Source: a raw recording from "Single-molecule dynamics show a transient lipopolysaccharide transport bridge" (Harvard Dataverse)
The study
The authors record single dye-labelled subunits (LptA, B, C, D or E) of the machine that carries lipopolysaccharide (LPS) from the inner to the outer membrane, in bacteria inferred to be live Escherichia coli, under several conditions.

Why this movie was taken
It is one of a set with and without arabinose, which induces an LptC-LptA fusion protein. This is an induced sample (from the file name; dose unknown). Grey spots are labelled LptB, the cytoplasmic ATPase of the inner-membrane complex; this identity is inferred from strain numbers, and tag and dye are unknown. TIRF lights only the cell side next to the coverslip; cell outlines are not shown. Single panel, no stimulus during filming. 150 frames, 0.50 s apart (0 to 74.8 s), from the start of a 200 s recording. The 30.7 µm square is a spot-rich crop, 0.080 µm per pixel, smoothed, with a static background subtracted and fixed contrast; the brightest objects saturate. No bleach or drift correction. Spots can also vanish by bleaching, blinking or leaving the lit zone; some may be dye stuck to glass. Brightness and spot counts cannot be compared between movies.

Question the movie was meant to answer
How long do individual LptB spots stay visible in place when the fusion protein is induced, compared with the uninduced control?

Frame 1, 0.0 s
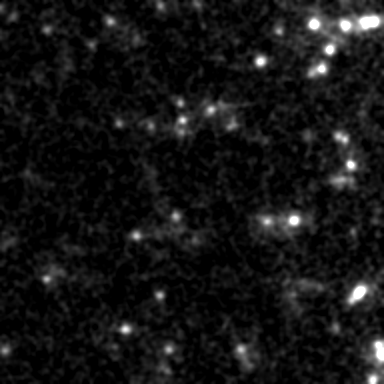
These bacteria, inferred to be E. coli, build an outer membrane whose outer leaflet is LPS, and the Lpt machine carries LPS there. From other work, an LptB dimer hydrolyses ATP on the cytoplasmic face of LptFG, which pulls LPS out of the inner membrane and pushes it through LptC onto a periplasmic bridge of LptA that docks on LptD-LptE in the outer membrane. A complex free of a bridge should diffuse in the fluid inner membrane, whereas one joined to the far less mobile outer-membrane translocon should be held in place. LptB staying put is therefore an indirect readout of bridging, and the experiment asks how the induced LptC-LptA fusion alters the time it stays.

At the start, labelled LptB appears as a few dozen compact spots, consistent with molecules that barely move during one exposure. Fainter haze and smears around some of them could be LptB diffusing within the same cells, or out-of-focus signal. The spots differ widely in brightness; the saturated and elongated ones probably hold several labels or close neighbours, and some may be dye on the glass. One frame cannot show dwell time, so whether these spots are bridged complexes remains open.

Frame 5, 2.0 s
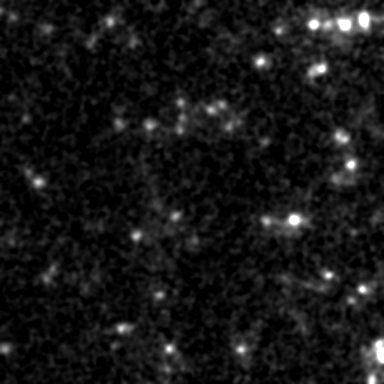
Over these 2 s most LptB spots hold their positions, as expected if the cytoplasmic ATPase belongs to complexes tethered through a bridge; LptB diffusing freely in the inner membrane would probably wander visibly or blur within half a second. Dye stuck to glass would also stay put, so stillness alone does not prove bridging. Close to one group of fixed spots, a faint haze changes shape from frame to frame, which fits a mobile LptB pool.

That population also turns over. One bright LptB spot is gone by 0.5 s, and a saturated, elongated object drops at the same step to two separate, dimmer spots, so it probably held several labels and lost at least one to bleaching or release. Another spot fades and recovers at the same place, more like blinking than unbinding and a fresh arrival. One LptB spot emerges by 1.0 s and stays, possibly a mobile complex being captured; another appears beside the haze only at 2.0 s, too late to judge.

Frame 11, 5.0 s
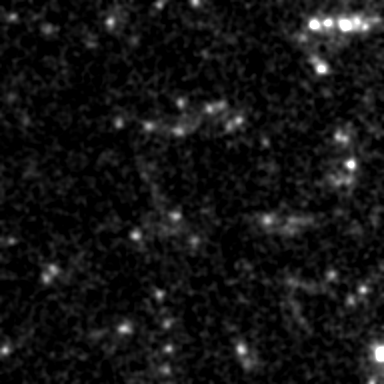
Most LptB stays anchored through these 3 s while a few molecules are lost abruptly, so the fixed population turns over one molecule or small cluster at a time. One isolated LptB spot, steady or slightly brighter until 4.5 s, is gone at 5.0 s, as is the saturated spot in the middle of another cell-sized patch. Another disappeared by 2.5 s, and the end member of the brightest group dimmed sharply by 3.0 s. Single-step loss fits bleaching of one dye or release into fast diffusion; the frames cannot separate these. The brightest group also gained: between two fixed members, LptB that was weak at first brightened to saturation by 3.5 s and is still held at 5.0 s, a probable capture.

Where the lost saturated spot was, a rod-like haze about 3 µm long remains, probably mobile LptB roaming one cell's inner membrane. Some haze surrounded the spot earlier, so it need not be the released molecule. The haze noted before keeps reshaping beside its fixed spot, supporting mobile and held pools in the same cell. One member of a close pair also vanishes at 5.0 s, with a faint spot now nearby: a short hop or an unrelated molecule.

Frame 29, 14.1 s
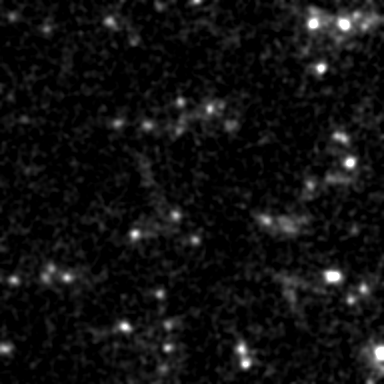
Fixed LptB shows gains as well as losses, which bleaching alone cannot produce. A new LptB spot settles beside an existing close pair by 8.0 s and is still there 6 s later. By 12.6 s two more hold position, one alone and one touching a long-lived spot where there had been a smear. These are probably mobile complexes captured onto a bridge, though dyes leaving a dark state or complexes entering the lit zone would look the same.

One faint LptB spot gives way to a much brighter one by 5.5 s, which holds still for about 5 s. Its centre then moves about 0.6 µm by 11.0 s and comes back by 13.6 s, and at 14.1 s it is wide, saturated and double-peaked, suggesting at least two neighbouring labels rather than one molecule.

Other stays are short: in the brightest group, LptB near the end brightens until about 11.5 s, then dims by 12.6 s, and the member gained earlier is gone by 8.0 s. Most other anchored LptB lasts all 9 s. Haze persists within the same cell-sized patches, supporting a confined mobile pool.

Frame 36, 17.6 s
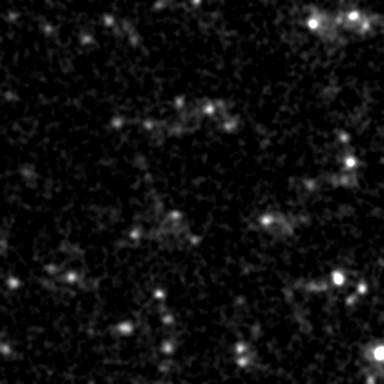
Some LptB is now letting go while most stays anchored. A bright, isolated LptB spot held still through 15.1 s; by 15.6 s its site was empty and a bright spot sat about 1.8 µm away, which dimmed sharply at 16.6 s and was gone by 17.6 s. That could be release, fast diffusion and brief recapture, followed by bleaching or escape. However, faint signal already lay near the second site at 15.1 s, so two unrelated molecules are also possible.

In the brightest group, a saturated spot dropped out at 15.1 s and another lit up a little over 1 µm away by 15.6 s, with the same ambiguity.

Fresh arrivals are not yet secure. Within a separate, crowded row of dimmer LptB, one spot lasted only from 16.1 to 16.6 s, perhaps a failed capture, and another new spot elsewhere has been visible for only about a second.

The broad saturated spot separates into two peaks about 0.6 µm apart at 16.1 to 16.6 s and is a single compact spot at 17.6 s, supporting several labels rather than one. One member of a close pair was lost by 16.6 s.

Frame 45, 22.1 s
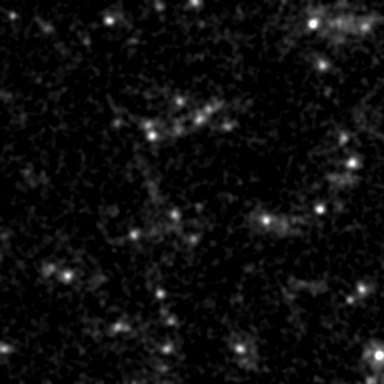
LptB keeps exchanging between held and mobile states, and this interval holds several short stays alongside many long ones. A saturated spot beside a close pair vanished between 17.6 and 18.1 s. If it held several labels, losing them all at once fits a cluster moving away better than independent bleaching, although a single bright object bleaching is possible. In the brightest group, another bright spot dimmed for one frame at 18.1 s, recovered through 19.1 s and was gone by 19.6 s, leaving rod-like haze at 22.1 s, so mobile LptB persists where anchored signal was lost.

One LptB spot settled against a row member by 20.1 s and is still there at 22.1 s, a probable capture. Below the brightest group, LptB alternated between two places about 2.6 µm apart: a spot appeared at 19.1 s, another lit the second place at 20.1 s, and the first was occupied again at 22.1 s. These are the two places that exchanged signal at 15.6 s, so roaming complexes may be stopping at preferred docking sites in one cell, or separate molecules may be blinking.

Elsewhere, one member of another close pair was lost, leaving haze. An isolated bright spot at 22.1 s is too new to interpret.

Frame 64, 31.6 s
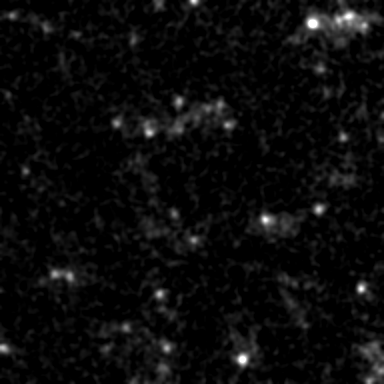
Anchored LptB is thinning out, and in several places the mobile signal outlasts the held signal. Two spots in the row were still compact at 25.1 s but had given way by 27.1 s to elongated haze that persists, consistent with release into one cell's inner membrane, although bleaching could simply expose LptB already roaming there. Beside another patch of haze, a spot saturated at 25.1 s was gone by 27.1 s; brightening before loss suggests a second label joined or the complex moved deeper into the lit zone.

Below the brightest group, both favoured places were occupied together at 24.1 s, so at least two LptB complexes visit this area and their alternation need not be one molecule hopping. The first place then emptied at 24.6 s while the second stayed bright to 26.1 s and was reoccupied with shifting position, before the first lit again from 28.6 to 29.6 s; both were empty at 30.1 s. Elsewhere, one spot was replaced between 25.1 and 27.1 s by one about 1 µm away that then held still through 31.6 s, again either a hop or a second molecule.

Several other LptB spots have kept their sites throughout these 9.5 s, so long holds coexist with short ones.

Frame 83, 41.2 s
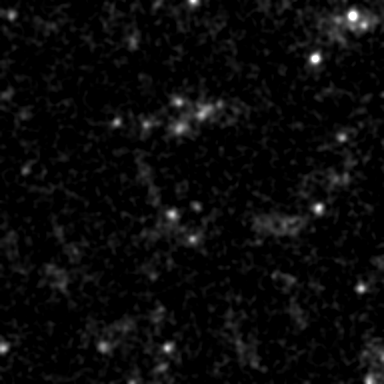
LptB is being released and captured in this interval, and the largest loss is the most stable member of the brightest group. That saturated spot had not moved or dimmed visibly since filming began; it weakened at 35.6 s and was gone by 36.1 s. A neighbour that lit up near 31.6 s stays saturated to 41.2 s, so the group loses one hold while keeping another.

The clearest captures come from a patch that was mostly haze. Within the row, diffuse LptB condensed by 38.2 s into a compact spot and a short elongated one, both still in place 3 s later. That fits roaming complexes docking onto bridges there, although crowded, overlapping labels could look similar.

Elsewhere, a bright spot dimmed by 33.1 s and was gone by 34.6 s, leaving rod-like haze about 4 µm long, so mobile LptB still occupies that cell. A saturated spot that had held for many seconds disappeared between 39.7 and 41.2 s, by bleaching or release.

Below the brightest group, both places were bright at 34.6 s and empty by 35.6 s, and a saturated spot appeared nearby at 41.2 s. These are brief stays, perhaps failed captures. Several isolated spots never moved, so long holds, or stuck dye, persist.

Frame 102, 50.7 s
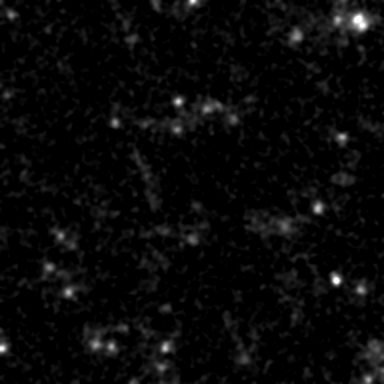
LptB is being captured again where only mobile signal was visible, which suggests docking sites remain available. In a patch that held only haze at 41.2 s, one compact spot formed by 44.7 s and two weaker ones by about 46.7 s; all three still hold at 50.7 s. Another single spot was replaced by a close pair that also persists. Recovery from a dark dye state remains possible.

A saturated LptB spot lights up by 45.2 s about 3 µm from a long-held one, is missing at 46.2 s, then sits roughly 0.8 µm from where it first appeared and settles further by 50.7 s. It ends within about 0.3 µm of the site that a saturated object occupied until 17.6 s. LptB is therefore returning to the same small area after a long gap, as expected if a docking site persists, although a long dark state cannot be excluded.

Some holds fail: below the brightest group, the saturated spot dimmed by 42.7 s and was gone by 44.2 s, with brief visits following. In the row, a compact spot faded to about half its brightness by 42.7 s and has flickered since, so that earlier capture looks short-lived. Beside one anchored spot, rod-like haze persists throughout, supporting coexisting held and roaming LptB.

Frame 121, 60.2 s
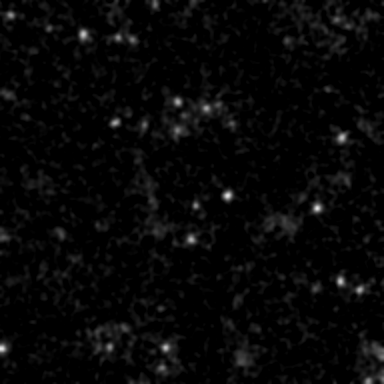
LptB's anchored pool shrinks here mainly because clusters and recent captures are lost, while many long holds continue. The brightest group collapses in stages: its saturated object dims by 52.2 s and only haze with a faint spot remains after 55.2 s. That fits several labels bleaching or leaving one by one. In the patch with three LptB spots at 50.7 s, the brightest is gone by 52.7 s and the second weakens and wanders from 53 s, while the third, faint, is still at its site near 58.7 s. One member of the close pair is gone by 58.7 s. Most of these holds lasted seconds.

Below the brightest group, a bright LptB spot appears by 52.2 s, shifts up to about 0.8 µm between views and is gone by 57.2 s, more like loose, brief holding than firm anchoring. In contrast, an isolated one lights up at 52.7 s and stays at a steady brightness through 60.2 s. No LptB haze surrounds it, so dye landing on the glass is at least as likely as capture in a cell.

The row's end member brightens, then drops by 58.7 s. Another bright spot dims and recovers repeatedly, favouring blinking or a second label coming and going. Three spots at 60.2 s are too new to judge.

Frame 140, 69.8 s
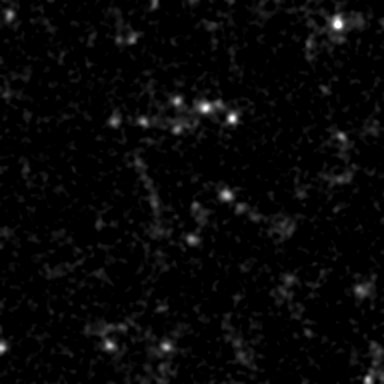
LptB revisits the same docking areas in this interval, and a bright new complex is held where the brightest group had collapsed. At one end of the crowded row, LptB builds up by 61.7 s, is compact from 63.3 to 65.3 s, has vanished by 66.3 s, and flashes at the same site at 68.8 s and again, brightly, at 69.8 s. Blinking explains that simply, but release and recapture on one bridge also fits.

Around the brightest group's former site, a saturated LptB spot shows for one frame at 63.3 s. A second lights up about 1.8 µm away by 64.8 s, and a third, over 3 µm from that one, from 65.3 s. The second and third shine together from 65.3 to 66.3 s, so they are separate LptB complexes rather than one object moving. The second is a brief visit, fading by 67.3 s; the third saturates and stays put to 69.8 s, a probable capture of a complex or cluster carrying several labels.

Losses continue: one member of a bright pair is gone by 61.7 s, and a bright isolated spot by 65.3 s. Several long-held spots and the roughly 4 µm rod-like haze persist, so held and mobile pools still coexist.

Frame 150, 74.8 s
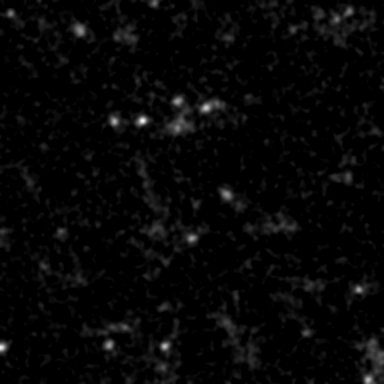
LptB continues to swap between held and mobile states: the brightest hold ends while a new one begins. The saturated spot standing alone beside haze, held for about 5 s, is gone by 70.8 s. Haze and brief, shifting spots remain around its site, so LptB still roams there, though bleaching could have removed the bright object itself. The flash of LptB at the row's end has already faded at 70.3 s and does not return, so it was a visit or a blink of about half a second rather than a lost hold.

A new LptB spot lights up by 70.8 s about 3 to 4 µm from a hazy pair and stays through 74.8 s, a probable capture or dye landing on glass. At the row's other end, an LptB spot that had long held its site disappears for one frame at 72.3 s and returns to the same site, best explained by blinking. Such gaps would make one hold look like two shorter ones. The row member next to it brightens from about 71.8 s and stays bright, suggesting that a second label has joined it or returned from a dark state.

Many spots still hold beside the rod-like haze. Whether the fusion changes their dwell time needs the uninduced control and a bleaching correction.

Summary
From other work, LptB powers LPS extraction on the cytoplasmic face of LptFG, and an LptC-LptA bridge reaches the outer-membrane translocon. A bridged complex should stay put, and an unbridged one should roam the inner membrane.

Labelled LptB showed both behaviours throughout. At 0 s it formed a few dozen compact spots, with fainter haze in rod-shaped, cell-sized patches. Most spots held position through 5 s while a few vanished abruptly. From the first seconds new spots also settled and stayed, so probable captures accompanied losses. Between 14 and 32 s, saturated objects in several patches gave way to haze. The most stable member of the brightest group was lost at 35.6 to 36.1 s. Compact LptB re-formed in hazy patches by 38 s and again at 44.7 to 46.7 s. Between 52 and 57 s the brightest group collapsed and another patch lost most of its spots. At 74.8 s fewer than half as many clear spots remained as at 0 s, several at sites occupied from the start, beside persistent haze. Bleaching contributed to the decline by an unknown amount.

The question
Partly. With the fusion induced, individual LptB spots stay from about half a second to the whole 74.8 s. Brief stays include the row spot at 16.1 to 16.6 s and visits below the brightest group near 34.6 s. Others last seconds to tens of seconds, such as the spots formed at 44.7 to 46.7 s, two of which were lost or failing by about 53 s. Six sites are occupied in at least 99% of frames, so their stays are cut off by the clip, or they are stuck dye or re-occupied sites; at least one of them has no LptB haze around it.

The comparison is only hinted at. Two uninduced and three other induced recordings of the set were followed in the same way. Of newly arrived spots visible for at least 1 s, 27% stayed 5 s or more here and 22 to 29% in the other induced recordings, against 16 to 17% in the uninduced ones. At 10 s or more the groups overlap (8 to 13% against 9 to 10%). The gap depends on how faint a spot is counted and how long a blink is bridged, the file names give different filming dates, there are only two controls, and bleaching is uncorrected. This is at most a weak sign of longer stays after induction.

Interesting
1. LptB haze fills elongated, cell-like patches and often remains after bright spots go (14.1, 31.6, 74.8 s). It could be unbridged complexes or LptB free of LptFG. I am fairly confident it is mobile, but not which form it is. Faster tracking of LptB alongside labelled LptF or LptG would separate them.

2. LptB returns to the same small areas. One site held a saturated object from 5.5 to 17.6 s and was occupied again, to within about 0.3 µm, by 50.7 s; the row's end was occupied at 51 to 57 s, 63 to 66 s and briefly at 68.8 and 69.8 s; and below the brightest group LptB kept lighting two places about 2 to 3 µm apart. This could mean persistent docking sites, perhaps single translocons recruiting repeatedly. Confidence is low to moderate, because blinking mimics it. Two-colour imaging with LptD, plus a measurement of dye blinking in fixed cells, would test it.

3. Some saturated objects split, dim in steps or vanish together, and one resolved into two peaks about 0.6 µm apart at 16.1 to 16.6 s. LptB complexes might cluster, or a dimer might carry two dyes; a dimer cannot explain peaks that far apart. Confidence is low, because neighbours can overlap and separate molecules can look like movement, as at 63.3 to 66.8 s, where two bright spots proved to be present together. Counting bleaching steps at sparser labelling, with faster frames, would test both ideas.

